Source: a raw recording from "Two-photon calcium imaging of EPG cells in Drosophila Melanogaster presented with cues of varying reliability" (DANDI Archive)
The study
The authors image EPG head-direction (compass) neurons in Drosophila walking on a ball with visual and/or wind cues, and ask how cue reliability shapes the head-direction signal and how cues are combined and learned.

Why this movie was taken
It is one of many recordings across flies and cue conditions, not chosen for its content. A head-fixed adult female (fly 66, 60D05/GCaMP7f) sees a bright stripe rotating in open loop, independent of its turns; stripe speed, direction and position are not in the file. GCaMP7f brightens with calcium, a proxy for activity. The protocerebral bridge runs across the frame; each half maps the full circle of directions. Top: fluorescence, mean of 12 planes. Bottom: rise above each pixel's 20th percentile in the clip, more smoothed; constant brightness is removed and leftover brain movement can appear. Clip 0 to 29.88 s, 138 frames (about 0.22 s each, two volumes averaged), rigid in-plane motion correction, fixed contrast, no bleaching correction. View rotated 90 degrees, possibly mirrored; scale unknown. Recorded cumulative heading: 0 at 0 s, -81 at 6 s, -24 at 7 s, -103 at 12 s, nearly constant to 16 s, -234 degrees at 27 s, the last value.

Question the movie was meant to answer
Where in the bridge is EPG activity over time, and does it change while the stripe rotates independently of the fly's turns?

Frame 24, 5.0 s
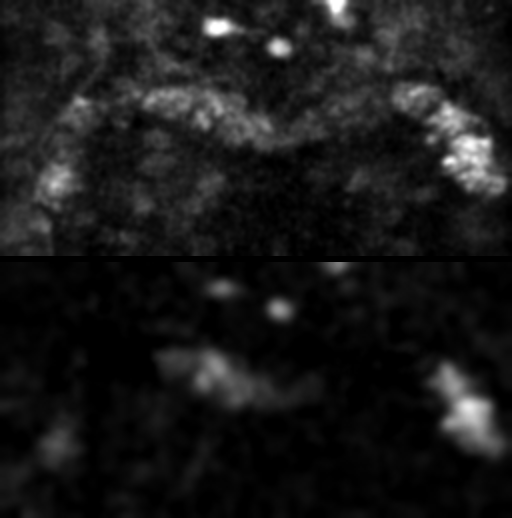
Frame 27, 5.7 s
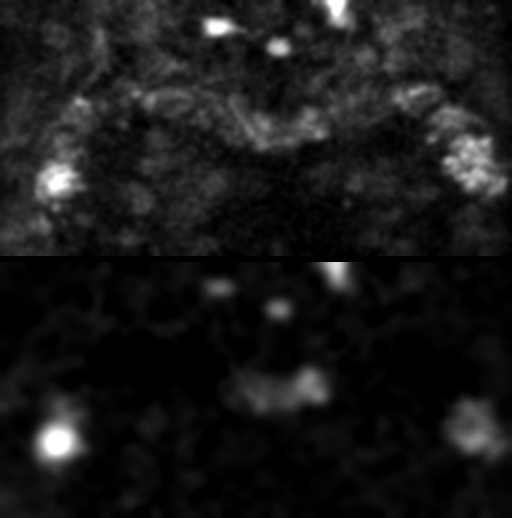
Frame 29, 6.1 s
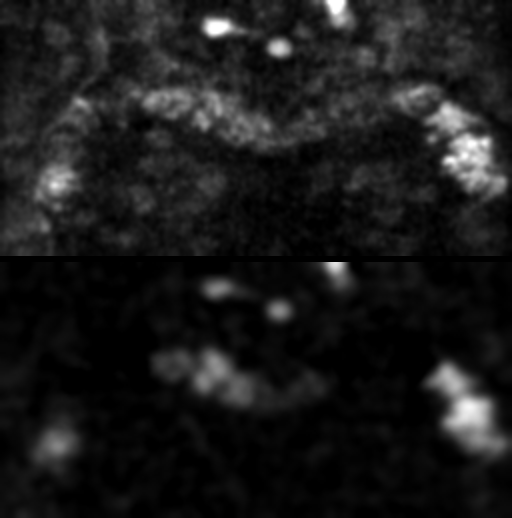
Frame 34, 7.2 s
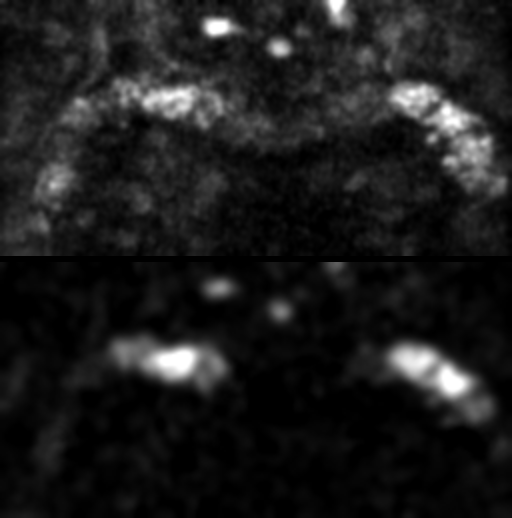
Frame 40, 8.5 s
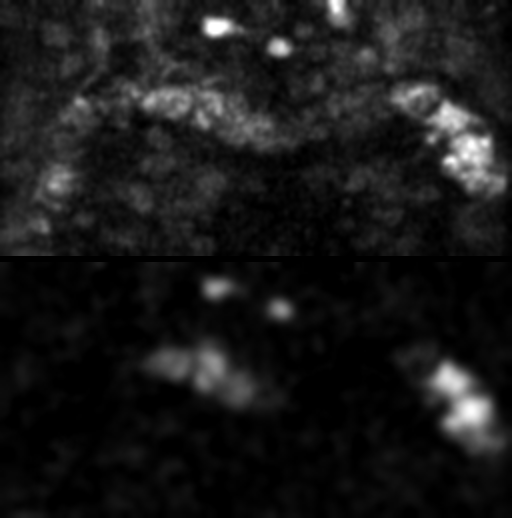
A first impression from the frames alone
A slow one-way rotation of the EPG bump, about 12-13 s per cycle, may underlie the reversals and run against the fly's net turning. Seen: similar bridge states recur in a similar order about 12-13 s apart. The bump sits beyond the seam (first arm outermost, second arm innermost) at 2.4-3.3, 14.4 and 27.3-28.1 s. It reappears on the near side at about 4.1, 16.1-16.4 and 28.8 s. It then tends to work from the inner to the middle glomeruli of the first arm (5.0 to 9.4; 16.4 to 24.6 s) before the middle-to-outermost state at 13.5 and 26.4 s. The first two sequences suggest one slow cycle with faster swings superimposed. Inference: two intervals of about 12-13 s imply roughly 30 degrees/s on average, in the direction opposite to that tied to falling heading, although recorded heading falls by 234 degrees. A steadily rotating stripe could produce the slow component while self-motion or drift produces the swings. This would soften the summary's view that reversals argue against stripe tracking. Caveats: the pattern was picked after the fact with only two intervals, the bump recrossed the seam at 5.7-6.1 s, the 12.0-12.4 s route is ambiguous, and there are half-ring jumps at 19.0 and 25.1 s.

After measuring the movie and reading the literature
Slow compass cycle is not established
A fly's compass activity seemed to circle slowly every 12-13 seconds, but over a 30-second clip that slow cycle is no clearer than chance wandering and is not shown to be one-way, while a faster rhythm of about 1.9 seconds, whose cause is untested, is the clear regular signal.

What is missing comes first: the stripe log, the rest of the trial and fast heading are not in the data, so whether any rhythm here follows the stripe is untested.

The first reader saw similar bridge states return about 12-13 s apart and proposed a slow one-way turn of the compass bump, perhaps following a steadily rotating stripe. The recurrence is there: three visits beyond the seam, two intervals, with a phase-spectrum peak at 12.5 s in the reader's direction. One of the paper's open-loop speeds, 30 degrees/s, has a 12 s period, so the guess was reasonable.

It is not established as a rotation. In 0 of 2 cycles is a full turn robust: the first nets +16 to +18 degrees at all six smoothing settings, and the second gives a full turn in 2 of 6 and almost none in 4 of 6. Near 12-13 s the bump mostly moves the opposite way, through blurred multi-lobed frames. The slow peak is locally significant in several tests but in none after correction (family-wise p 0.19-0.44). A 30 s excerpt holding 2.4 cycles can yield such a peak by chance. Bump and heading steps are uncorrelated.

The clearest regular signal is another one. A 0.53 Hz line stands 10-11 times above surrogates in the bridge, unmatched by 1000 surrogates in each of two runs, keeps its phase over thirds of the clip, progresses from inner to outer glomeruli in both arms, and is missing from image motion and off-bridge tissue. The fly's other open-loop clip has 0.515 Hz. Flies 30 and 68 have 0.18 and 0.26 Hz, near listed stripe speeds, which shows that the test finds visible rhythms.

I infer, at about 0.6, that a fast stripe tugged this bump once per pass. Several measurements speak against it: the frequencies run 4-8% above nominal speeds; a component near 0.52 Hz is found in all five open-loop movies, with only two explicable as harmonics of a slower line; one half of the closed-loop movie has a weak 0.505 Hz peak (local p 0.004, family-wise 0.11); and the velocity-pull model gives only 0.063. A rhythm of the fly itself stays possible at 0.2, and the reader's 30 degrees/s stripe at 0.15-0.2.

The nearest paper opened is the source (PMC12321575), whose Extended Data Fig. 7 I could not see. Its stripe trace for this file would settle the matter.

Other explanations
(1) A 30 degrees/s stripe (12 s) drives the slow cycle, as the reader proposed: 0.15-0.2. For: a listed speed; peak at -0.080 Hz; locally significant in several tests; mean offset to a -30 degrees/s stripe similar in three windows (122, 126, 148 degrees; resultants 0.47, 0.43, 0.40; the last two overlap). Against: 0 tests survive correction, mirror peak, first cycle nets near zero, and it does not explain 0.53 Hz except as a 6th harmonic.

(2) The 1.9 s line is intrinsic to the fly or behavioural: 0.2. For: near 0.52 Hz in both clips of fly 66 and in fly 65, plus a weak closed-loop peak at 0.505 Hz. Against: stable phase for 30 s. Turning at this rate cannot be tested with 1 Hz heading.

(3) Image motion, light leak or aliasing makes the 1.9 s line: about 0.05. Against: motion 0.06-0.12 px SD with no peak there; off-bridge blocks lack it. Averaging two volumes leaves a 2.3 Hz limit; a roughly 4 Hz source could alias but would be attenuated, and it should not progress along both arms.

(4) Self-motion drives the slow cycle: below 0.1, but weakly tested. Correlation -0.02, and the bump moved at 12-16 s with heading nearly constant.

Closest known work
Nearest opened: PMC12321575 (source paper). Same: the same dandiset and genotype, and an open-loop rotating stripe at set speeds. Left over: a line-spectrum description of one 30 s clip, which is not new biology without the stripe log. PMC5440168 (opened; keyword search for open-loop gave no match): heading and angular-velocity circuit; nothing on this. Not openable: PMC4704792, PMC6320684; PMC7753972 was also requested. Their content on visual anchoring is recalled from memory and not tested. Seven searches showed no paper on stripe-period lines in EPG bumps, but the search covers only titles and abstracts.

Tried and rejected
Correction of my first draft: I had cited a missing 0.52 Hz line in total brightness as evidence against the fast-stripe reading. Tested against surrogates it is present (0.535 Hz, family-wise p 0.014); the raw spectrum in a check had hidden it under slow change. I had also called the closed-loop movie free of the line; split into two 30 s halves, one has a 0.505 Hz peak, local p 0.004, family-wise 0.11.

Rejected: background as a stand-in stripe log (no usable line in this clip). Heading regression (1 Hz sampling). Counting turns in the second cycle (depends on smoothing). The velocity-pull model (insensitive: no significant line in the sister clip). Fly 65's phase, because its bridge was poorly sampled.

Processing: averaging 12 planes and two volumes, 8-bit display scaling and 30 s excerpting. The short excerpt gives a 0.033 Hz resolution and only 2.4 slow cycles, so excerpting could by itself produce an apparent 12 s cycle. Plane averaging can blur multi-lobed frames and make direction at the seam ambiguous. No processing step has a 1.9 s period.

